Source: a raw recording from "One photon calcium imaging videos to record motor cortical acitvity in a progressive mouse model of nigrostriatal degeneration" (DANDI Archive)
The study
MitoPark mice, which gradually lose nigrostriatal dopamine neurons, and control mice are imaged repeatedly at several ages during a reach-to-grasp task, to follow primary motor cortex (M1) activity and skilled movement as striatal dopamine declines.

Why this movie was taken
It is one of many recordings in that series, not chosen for what it shows; it may be uneventful. MitoPark mouse ncb1855, 20-week age point, freely moving; M1, listed as layer 5 intratelencephalic neurons, seen from the side through a prism GRIN lens with a head-mounted one-photon microscope. Viral CaMKII-GCaMP6f in excitatory neurons brightens as calcium rises. Left: fluorescence with out-of-focus glow; any blood vessels look dark. Right: same field, local dF/F with field-wide changes removed, zeroed at each pixel's 25th percentile, -0.2% (black) to +3.0% (white); active neurons flash as bright spots, but vessel edges can also show with motion or width changes. Recorded at 20 Hz, 7 raw frames averaged per frame (about 0.35 s), so brief events are blurred. The clip is 0 to 59.45 s of a recording of about 20 min. No reach times or scale given; no motion or bleaching correction; orientation may be rotated or mirrored.

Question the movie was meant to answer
Which cells in this M1 field show calcium changes during the session, when, where and how often?

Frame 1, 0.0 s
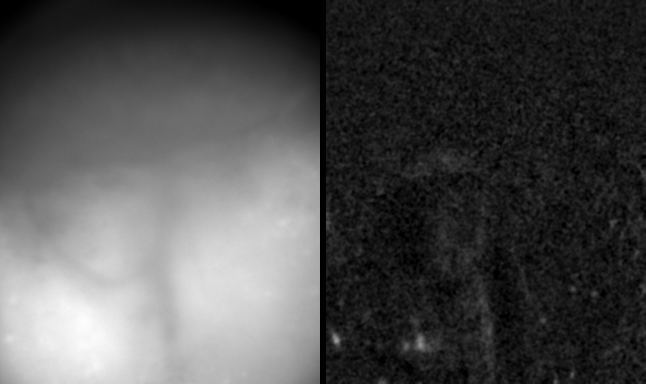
The excitatory neurons of this primary motor cortex field are mostly quiet at the start, with only a few showing raised calcium. Listed as layer 5 intratelencephalic cells, they would project within cortex and to striatum, where dopamine normally tunes how cortical commands shape a reach. In MitoPark mice, mitochondrial failure in dopamine neurons gradually removes that input; by 20 weeks other work finds striatal dopamine and its evoked release strongly reduced (PMC11612846), though this clip cannot measure it. When a neuron fires, voltage-gated channels admit calcium, GCaMP6f binds it and brightens, then fades over several hundred milliseconds. Each flash here is probably a burst, since isolated single spikes are mostly missed in population imaging (PMC8060029).

The labelled tissue glows on either side of a large vessel, whose blood absorbs light, and a thinner curved branch. The dim region beyond may express little sensor or be poorly lit. On the curved branch's side, a compact pair of spots and another at the field edge are the clearest candidate active cells; fainter spots lie across the large vessel. All need to rise and fall to be confirmed. The diffuse streak along the large vessel follows its wall, so it probably reflects motion or a width change. The experiment now asks which cells fire, how often, and whether together.

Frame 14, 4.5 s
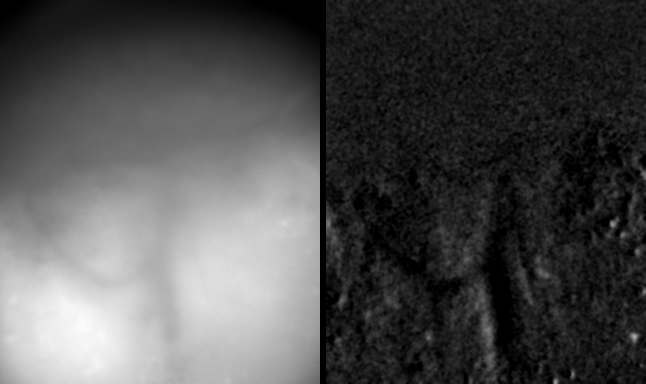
Different M1 neurons take brief turns at being active rather than the field firing together. The compact pair on the curved branch's side fades to near baseline by about 2 s, one member outlasting the other, and the field-edge spot fades with it. This decline supports them being GCaMP6f transients, as the sensor releases calcium that the cell pumps out. As they decline, another spot on that side rises from about 1.4 s, is brightest near 3 s and is nearly gone by 4.5 s, while a spot across the large vessel flares at 0.7 s and drops within a second. Such staggered bursts suit sparse cortical firing, but without reach times their role is unknown.

By 4.5 s the tissue has probably shifted: bright and dark flanks pair along the large vessel, and the labelled tissue turns mottled. That pattern had vanished at 2.1 s and returned, so displacement, perhaps from head movement, fits better than dilation alone. New spots now, including a compact one near the field edge across the large vessel, are only candidate cells.

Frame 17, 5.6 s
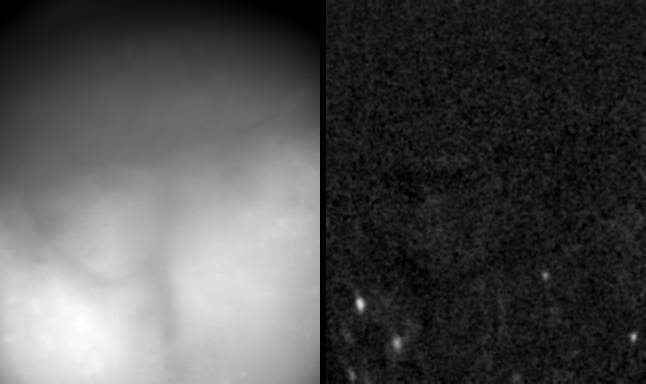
Two neurons on the curved branch's side switch on together between 5.2 and 5.6 s, becoming the brightest cells in the field just as the tissue settles. Each goes from background to a compact flash within about 0.35 s, the fast rise expected when a burst of spikes opens calcium channels and GCaMP6f binds the incoming calcium. Their shared onset could reflect common input, perhaps linked to a movement that just ended, or chance; one pairing cannot tell.

Across the large vessel, a neuron close to the vessel rises by 4.9 s, peaks near 5.2 s and is already fading. The candidate near the field edge there stays lit throughout, even after the motion pattern clears, so it is probably a real, longer-active cell. The paired vessel flanks persist at 4.9 s, weaken at 5.2 s and are gone by 5.6 s, fitting tissue returning to its usual position. The mottled spots higher along that edge vanish with them, so most were probably displacement, not firing.

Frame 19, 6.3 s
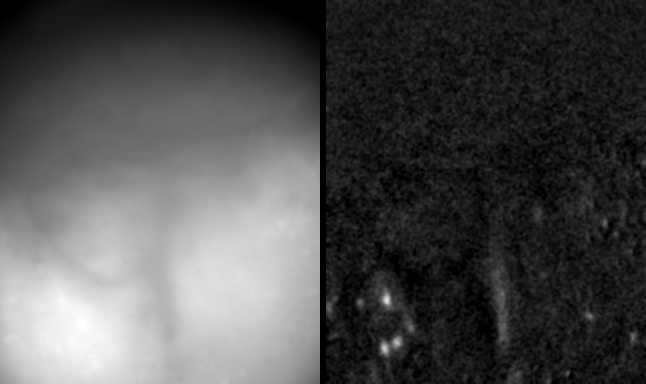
Activity on the curved branch's side passes through a local cluster of M1 neurons instead of ending with the first two. That pair has already diverged: the one nearer the field edge fades to a faint spot by 6.3 s, while its partner stays bright at 5.9 s before dimming, so a shared onset did not mean equal firing. Beside the partner, one neuron rises at 5.9 s and is fading by 6.3 s. Another between the original two goes from faint to the brightest in the field, and one more appears next to the partner. The earlier cells hold their positions, so these are probably separate calcium transients. Such staggered recruitment could reflect shared input or local excitation; 0.35 s averaging cannot tell who drives whom.

Across the large vessel, the vessel-side neuron returns to baseline and the field-edge cell dims. The streak along the vessel and fine mottling return at 6.3 s, fitting renewed tissue motion, perhaps with a vessel-width change, so new faint spots there remain uncertain.

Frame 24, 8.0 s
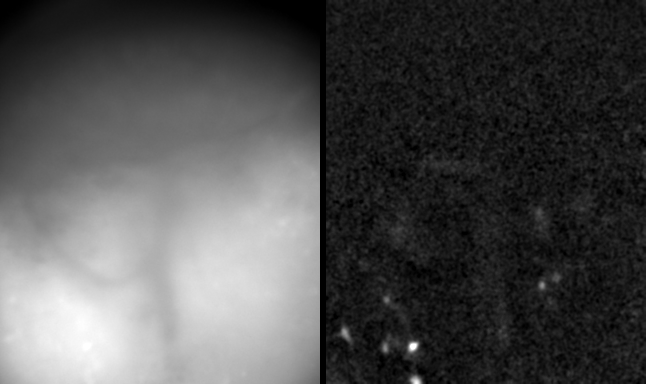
Activity is handed on to a new set of M1 neurons on the curved branch's side. The cell that was brightest at 6.3 s peaks near 6.6 s, as does one of the two adjacent cells beyond it, whose neighbour is already dimming. Both then fade over about a second, as expected once a burst ends and calcium is cleared. Meanwhile, an elongated source nearer the side edge rises to a maximum around 7.3 s; it may be a cell with a proximal dendrite, or two overlapping cells. Another neuron appears at 7.3 s and brightens through 8.0 s, when it is also visible in the raw fluorescence, while one at the field margin climbs alongside it.

Across the large vessel, one spot flashes at 7.0 s and wanes as a separate one below it rises, joined by a faint neighbour at 8.0 s. The mottling clears by 7.0 s and the vessel streak nearly vanishes by 8.0 s, yet these compact sources persist, so most are probably real transients. Sequential firing within groups is evident, but not what drives it.

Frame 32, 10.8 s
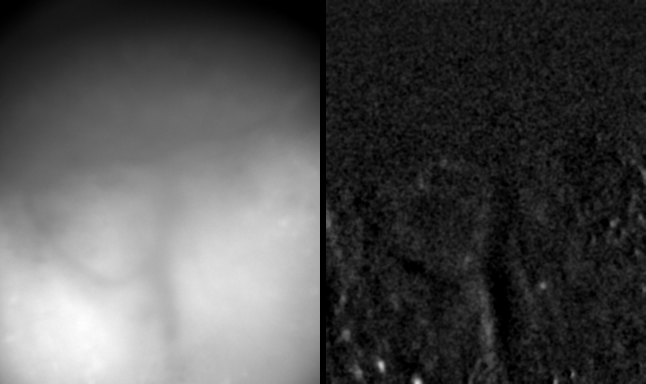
Some M1 neurons fire again while others take their turn, so individual cells are active repeatedly, not just once. Across the large vessel, the cell lit at 8.0 s gives way to its neighbour at 8.4 s. Both are weak or gone by 9.1 s, then the first returns at 9.4 s and stays active through 10.5 s, consistent with a second burst. On the curved branch's side, the elongated source dims and flares again at 9.4 s.

The brightest cell at 8.0 s fades within about 1.4 s, while the field-margin neuron stays bright to 10.8 s, suggesting repeated firing that keeps its calcium high. One cell peaks briefly at 9.8 s, and another near the field edge appears at 10.5 s.

At 10.8 s dark and bright bands flank the large vessel and edge mottling returns, probably renewed tissue displacement. The spots already present at 10.5 s remain credible cells; the new edge spots do not yet. A diffuse glow near the curved branch, already present by 8.0 s, is stronger from 9.1 to 9.8 s. It is strong at 9.1 to 9.4 s, when the vessel streak is faint, so out-of-focus neuronal activity or local blood volume could explain it better than tissue motion.

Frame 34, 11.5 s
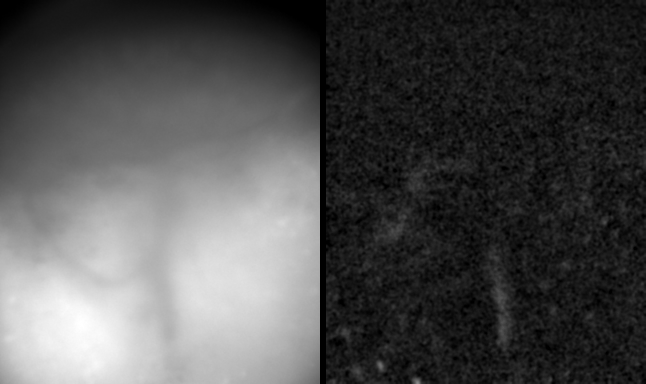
The active M1 neurons wind down together, leaving the field almost quiet by 11.5 s. On the curved branch's side, the field-margin neuron and the neighbouring bright cell dim over about 0.7 s but stay visible, as expected when firing slows and calcium is cleared faster than it enters. The neuron just across the large vessel, lit at 10.8 s, weakens by 11.2 s and is then lost. Because the tissue also moves back, some of this drop may not be a change in calcium.

The displacement pattern holds through 11.2 s, then the paired vessel flanks and edge mottling vanish within one averaged frame. Most of the new edge spots go with them, so they were probably not firing cells. The vessel now carries a bright streak on its other flank without a dark partner. The labelled tissue on both sides shifts with it, back past its resting position, so displacement explains the streak better than narrowing. The diffuse glow near the curved branch, weaker at 10.8 s, regains its earlier strength at 11.5 s. Tissue position explains much of that dip, but not why the glow was already strong before the tissue moved, so out-of-focus activity remains possible.

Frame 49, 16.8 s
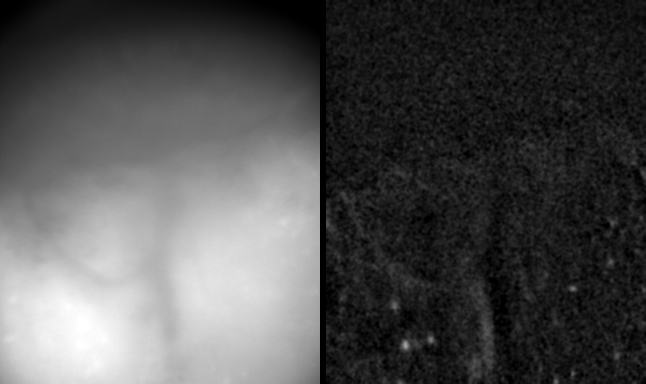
The M1 neurons return from their lull in a staggered sequence, and at least one cell fires twice. The first to restart lies on the curved branch's side: it is the brightest cell in the field at 12.2 s and fades over about a second. Across the large vessel, two neighbouring neurons are lit at 12.6 s; one brightens through 13.3 s and wanes by 14.0 s, while a cell nearer the vessel, active at 8.0 to 10.5 s, fires again at 13.6 s. On the curved branch's side, one neuron flashes at 13.3 s and drops to background. Its neighbour is lit by 14.0 s and stays bright through 16.1 s, longer than one GCaMP6f decay, so it probably fires repeatedly. As it dims, the first returns and is bright at 16.4 to 16.8 s. Two more cells are lit at 15.0 s: the elongated one is gone by 16.1 s while its partner persists, so here too shared activity does not mean equal firing.

The vessel streak and the glow near the curved branch fade over roughly two seconds. The tissue itself drifts back over the same period, so gradual settling explains the streak, and probably part of the glow, without a vessel-width change. By 16.8 s paired vessel flanks mark renewed displacement, so new edge spots remain uncertain.

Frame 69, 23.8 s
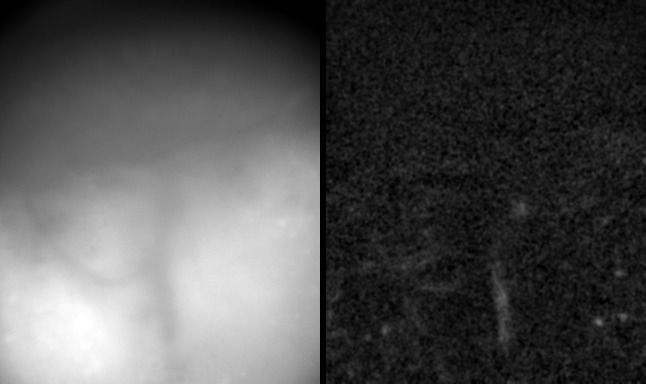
M1 activity narrows to a few brief events, mostly one or two neurons at a time, before cells across the large vessel take over. The three branch-side cells lit at 16.8 s are faint or gone by 17.8 s, when a neuron lying among them becomes the brightest in the field, peaking at 18.2 s. It is dimmer but still lit at 19.2 s and nearly gone by 20.3 s, outlasting one GCaMP6f decay, so it probably fired more than one burst. A weaker neuron nearer the curved branch emerges at 19.2 s and persists through 21.7 s, and another near the field edge is lit at 21.3 to 22.0 s.

The paired vessel flanks last through 21.3 s, suggesting a held change in tissue position, perhaps with posture, rather than a brief jolt, and clear at 21.7 s. By 22.7 s the branch side is nearly silent.

Across the vessel, a cell that fired at 7.0 s flashes again at 22.0 s. Another is brightest at 22.7 s and dims slowly; two neighbours follow, one peaking at 23.4 s and the other rising at 23.8 s. The broader glow beside the large vessel could be an out-of-focus cell. The vessel streak strengthens at 23.8 s, now on the opposite flank, because the tissue has shifted the other way.

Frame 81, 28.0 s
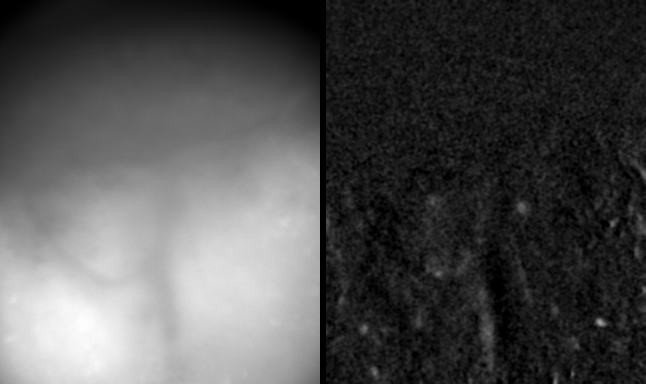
On the curved branch's side, two M1 neurons fire brief bursts almost together while cells across the large vessel stay active longer. One near the field edge is lit by 24.5 s and brightest at 24.8 s; the other rises at 24.8 s and is the brightest in the field at 25.2 s, with the tissue briefly settled. Both are faint by 25.9 s, a decline that fits GCaMP6f decay after a single burst. Another neuron on that side follows at 26.6 s and dims by 27.6 s. Across the vessel, a cell rising at 23.8 s is bright at 24.1 s, falls to about a third by 25.2 s, returns at 25.5 s and is still strong at 28.0 s. It is bright whether the tissue is shifted or settled, so it probably fires again.

The glow beside the vessel becomes more compact and persists at 27.3 s, when the vessel streak is absent. This strengthens the case for a slightly defocused neuron with sustained firing. A rounded glow within the curve of the branch peaks at 25.2 to 25.5 s, more than tissue displacement accounts for, and could be a deeper cell.

By 28.0 s the vessel's bright and dark flanks have swapped sides, which fits tissue displaced in the opposite direction better than dilation alone. New edge spots therefore remain uncertain.

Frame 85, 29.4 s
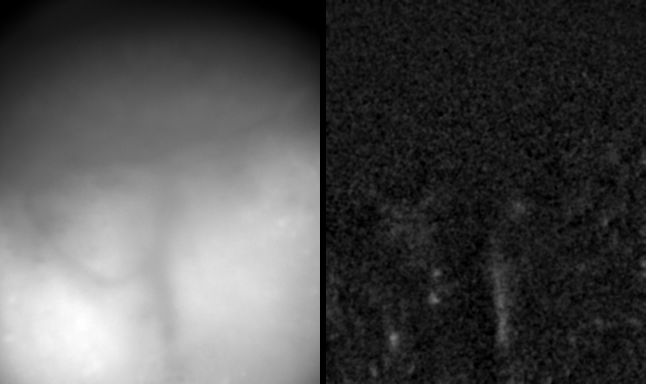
On the curved branch's side, M1 activity moves to a new neuron just beyond the branch and then to another farther out. The first emerges at 28.3 s, is bright from 28.7 to 29.0 s and dims by 29.4 s, as expected for a short burst followed by calcium clearance. A compact source overlying the branch, already faintly lit, strengthens alongside it and fades with it. They may share input, though the vessel's position makes the second less certain. The farther neuron appears only at 29.4 s.

Across the large vessel, the cell bright at 28.0 s weakens as a neighbour flashes at 28.3 s; both are nearly gone by 29.0 s. The rounded vessel-side source stays lit through 29.0 s, then fades as the vessel streak strengthens. That opposite course further supports a slightly defocused neuron.

The edge mottling and the vessel's dark flank largely clear by 29.0 s. At 29.4 s the tissue shifts the other way and the broad streak returns with it, so the streak marks displacement, not a change in vessel width. The diffuse glow within the branch's curve also strengthens then, so displacement probably contributes to it here and this rise alone is weak evidence for a deeper cell.

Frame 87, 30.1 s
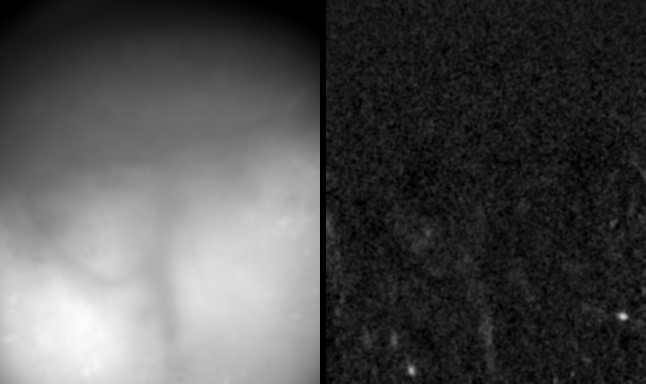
M1 activity shifts again, with a neuron near the side edge across the large vessel firing a strong burst while another takes over on the curved branch's side. The first goes from background at 29.7 s to the brightest cell in the field at 30.1 s. It also appears in the raw fluorescence, so a calcium rise is much more likely than an edge artefact. On the branch's side, the farther neuron strengthens at 29.7 s and drops sharply by 30.1 s, while one closer to the field edge emerges and brightens. The cell beyond the branch and the source overlying it keep fading together, fitting calcium clearance after their shared activity.

The vessel streak weakens and moves to the opposite flank within one averaged frame, so the tissue has probably shifted. That could exaggerate the farther neuron's drop. The glow within the branch's curve weakens at the same moment, so part of it depends on tissue position, but a faint rounded patch remains and a deeper cell is not excluded.

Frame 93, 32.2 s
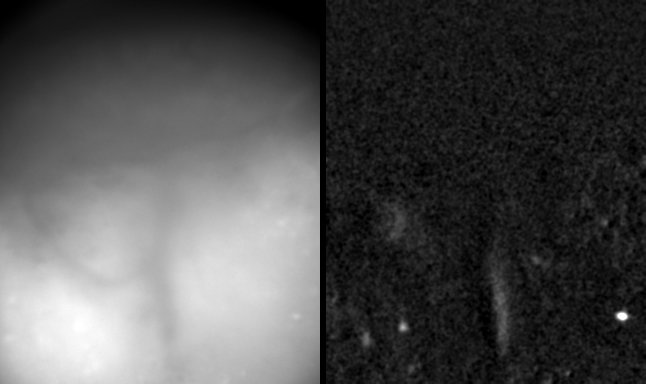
The neuron near the side edge across the large vessel keeps firing, while the cells on the curved branch's side fall silent and then restart. In the raw fluorescence the first climbs for about 1.4 s to a peak near 31.5 s and has begun to fall by 32.2 s; its steady look in the local-change view is only the display reaching its limit. So long a climb is too slow for one brief burst read through GCaMP6f, so the cell probably fires repeatedly until about 31.5 s.

On the branch's side, the cell near the field edge fades by 31.1 s, when the tissue is briefly settled, so calcium clearance fits better than displacement. A source between the branch and the side edge appears at 31.8 s and persists, and a compact neuron beside it flashes at 32.2 s.

Paired vessel flanks and the branch outline appear at 30.4 to 30.8 s, clear, return at 31.5 s and clear again, fitting back-and-forth tissue movement. The vessel streak rises at 31.8 s as the tissue shifts the other way. The branch-side glow is already rising at 31.5 s, before that shift, so displacement alone does not explain it; out-of-focus activity or local blood volume may contribute.

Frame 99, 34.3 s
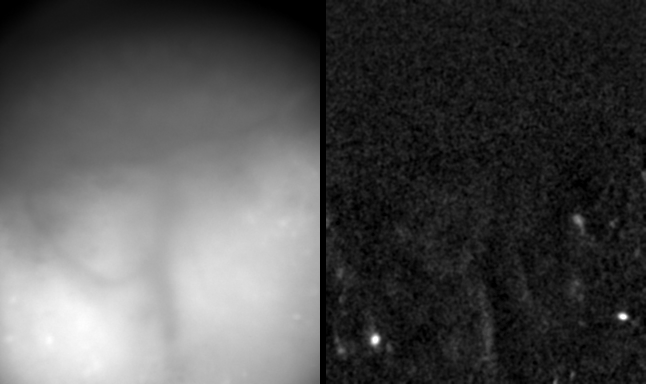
On the curved branch's side, activity passes between two adjacent M1 neurons, while the side-edge cell across the large vessel keeps winding down. The compact cell bright at 32.2 s fades to background by 33.2 s, as expected after a short burst. The source between the branch and side edge peaks near 32.5 s and dims as its immediate neighbour emerges, clear by 33.2 s. That neighbour climbs to a maximum around 33.9 s and also appears in the raw fluorescence. This slower rise suggests calcium building up over continued firing. The side-edge neuron holds its position, so a tissue shift is unlikely to explain the handover. Its raw fluorescence drops by about a third between 32.2 and 33.2 s, recovers slightly at 33.6 s and is lower again by 34.3 s. This slow, uneven fall suggests that its firing tapers instead of stopping at once.

Across the vessel, another neuron appears at 33.9 s, when the tissue is settled, and strengthens. The vessel streak and branch-side glow both clear at 33.9 s; a fainter streak then returns on the opposite flank, so other new edge spots remain uncertain.

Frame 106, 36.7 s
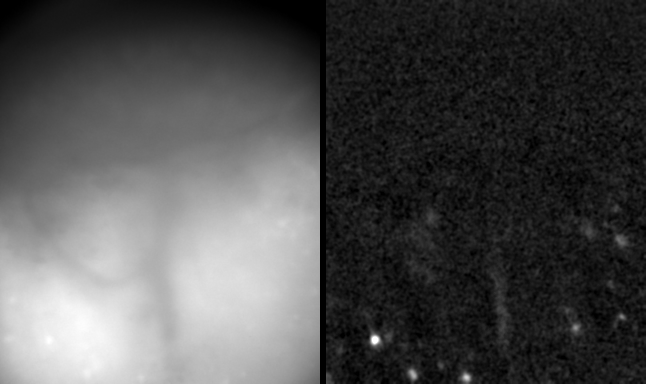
One M1 neuron on the curved branch's side probably keeps firing in renewed bursts while the long-active side-edge cell across the large vessel winds down. The first dims at 34.6 s, recovers by 35.0 s and climbs higher still by 35.7 to 36.0 s. A fainter neighbour flares near 36.4 s and fades. The side-edge cell falls steadily, still clear at 35.7 s and faint only by about 36.7 s, fitting calcium clearance as its firing slows.

Along the field edge on the branch's side, one neuron shows briefly at 35.0 s and returns at 36.7 s, while another nearer the large vessel emerges at 35.7 to 36.0 s. Both are strong at 36.7 s and visible in raw fluorescence, so two real transients are likely.

Paired vessel flanks and mottling, strong at 35.0 and 36.4 s, mostly clear by 36.7 s, fitting renewed displacement and settling. Across the vessel, one spot lit from 36.4 s persists and is a likely cell; others remain tentative. A compact spot within the branch's diffuse glow also persists, so a defocused neuron there is possible.

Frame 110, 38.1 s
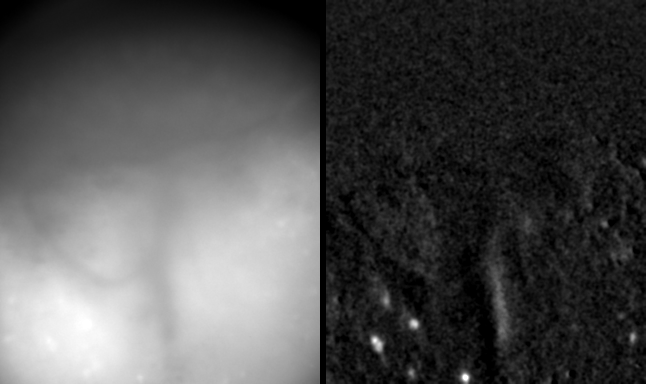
On the curved branch's side, M1 activity spreads from one long-active neuron to several close neighbours. That neuron stays intense through 37.4 s, then dims as a cell touching it lights up at 37.8 s. The first keeps its position, so this is probably a second transient rather than a shift. A fainter source toward the branch shows from 37.1 to 37.4 s, then a different one beside it and a compact neuron nearer the branch both appear at 37.8 s. The compact neuron brightens further by 38.1 s. Shared input or local excitation could recruit such a cluster.

The two field-edge neurons diverge: one peaks near 37.1 s and fades, while the other stays strong, probably through continued firing. Across the large vessel, one cell fades by 37.8 s as another near the side edge flares at 37.4 s.

Within the branch's curve, the compact spot is clearest at 37.4 s as the broad glow weakens, strengthening the case for a defocused neuron. Paired vessel flanks and mottling at 38.1 s mark renewed displacement, leaving its loss then uncertain.

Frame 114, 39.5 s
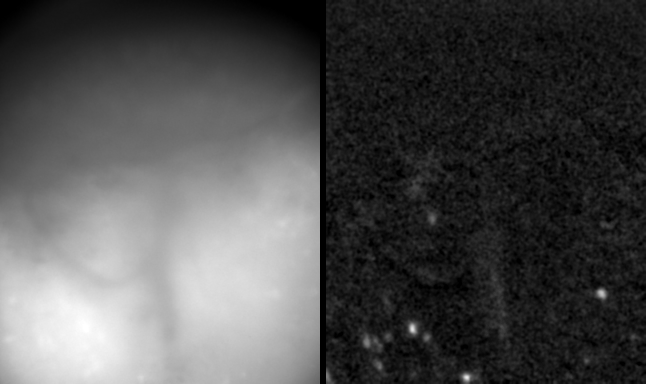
M1 activity on the curved branch's side passes between close neighbours while a new neuron fires across the large vessel. The compact neuron nearest the branch seems to give way to one almost touching it: the source elongates at 38.5 s, then settles slightly toward the field edge and peaks near 39.2 s. The tissue looks similarly displaced at 38.1 and 38.8 s, yet the source sits in different places, so two overlapping cells are more likely than a shift. A fainter neighbour joins at 39.5 s. The long-active neuron and its partner fade over about a second, fitting calcium clearance, while the strong field-edge neuron falls more slowly from its 38.1 s peak, probably because some firing continues.

Across the vessel, the side-edge cell fades. Another cell appears faintly at 39.2 s and is strong, also in raw fluorescence, by 39.5 s. A blurred source nearer the vessel peaks at 38.5 s, perhaps a defocused neuron.

By 39.5 s the paired flanks have cleared, yet a compact spot within the branch's curve strengthens, supporting a neuron there.

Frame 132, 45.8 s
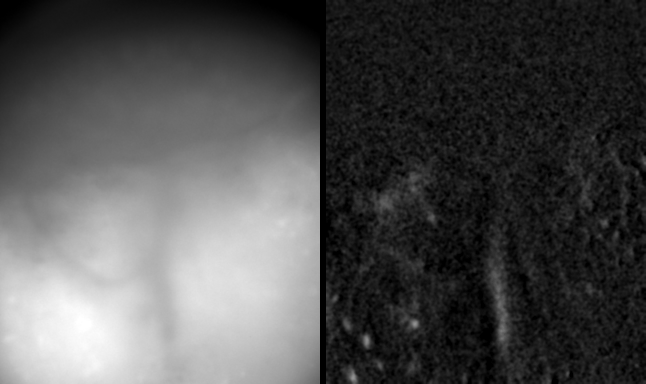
One M1 neuron on the curved branch's side sustains high activity while its neighbours fire more briefly. Faint at 39.5 s, it is the brightest cell in the field by 40.6 s, just after a close neighbour flashes at 39.9 s. It drops to about half at 42.3 s, recovers by 43.0 s and stays strong through 44.8 s before dimming. GCaMP6f decay after one burst is too short to explain this, so the neuron probably fires in renewed bursts. A faint tail at 40.6 s could be its proximal dendrite. A second neuron nearer the side edge is bright at 44.8 s and fades by 45.8 s. The cluster near the branch flickers on and off, while the strong field-edge neuron winds down by 42.7 s.

Across the large vessel, the cell lit at 39.5 s drops out by 40.6 s. It returns at 42.0 s beside a close neighbour, and both fade by 43.7 s.

The compact spot within the branch's curve holds its place throughout, further supporting a defocused neuron. A broader glow beside it grows from about 43 s and stays strong at 44.8 s although the vessel streak weakens and the mottling clears. Displacement therefore does not explain it; out-of-focus activity or local blood volume could. Mottling at 45.8 s again leaves new edge spots uncertain.

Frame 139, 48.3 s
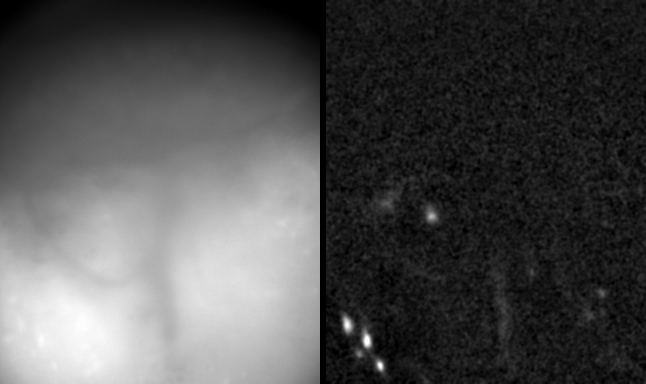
Three neighbouring M1 neurons on the curved branch's side become active almost together and stay active, a more synchronous episode than most of the earlier handovers. Two of them had fired moments before, the long-active cell and the one nearer the side edge; the third joins from near baseline. All three brighten by 46.2 s and are intense by 46.5 to 46.9 s. They remain lit at 48.3 s, longer than GCaMP6f decay after one brief burst, so they probably keep firing. The middle cell dims at 47.9 s and recovers, perhaps with a renewed burst, while the third brightens again. Shared input could explain the common onset, though local excitation is possible. The cell nearer the branch fades as they rise.

Across the large vessel, one neuron peaks near 46.5 s and wanes by 47.6 s, probably after a shorter burst.

Within the branch's curve, a compact source brightens from 46.5 s, peaks around 46.9 to 47.6 s and then slowly dims. It rises as the edge mottling clears and outlasts the weakening vessel streak, so a neuron is now the best explanation. The broader glow beside it peaks near 47 s and then falls, in a course smoother than the fluctuating streak. Displacement fits it poorly, so another out-of-focus source or a local blood-volume change is more likely.

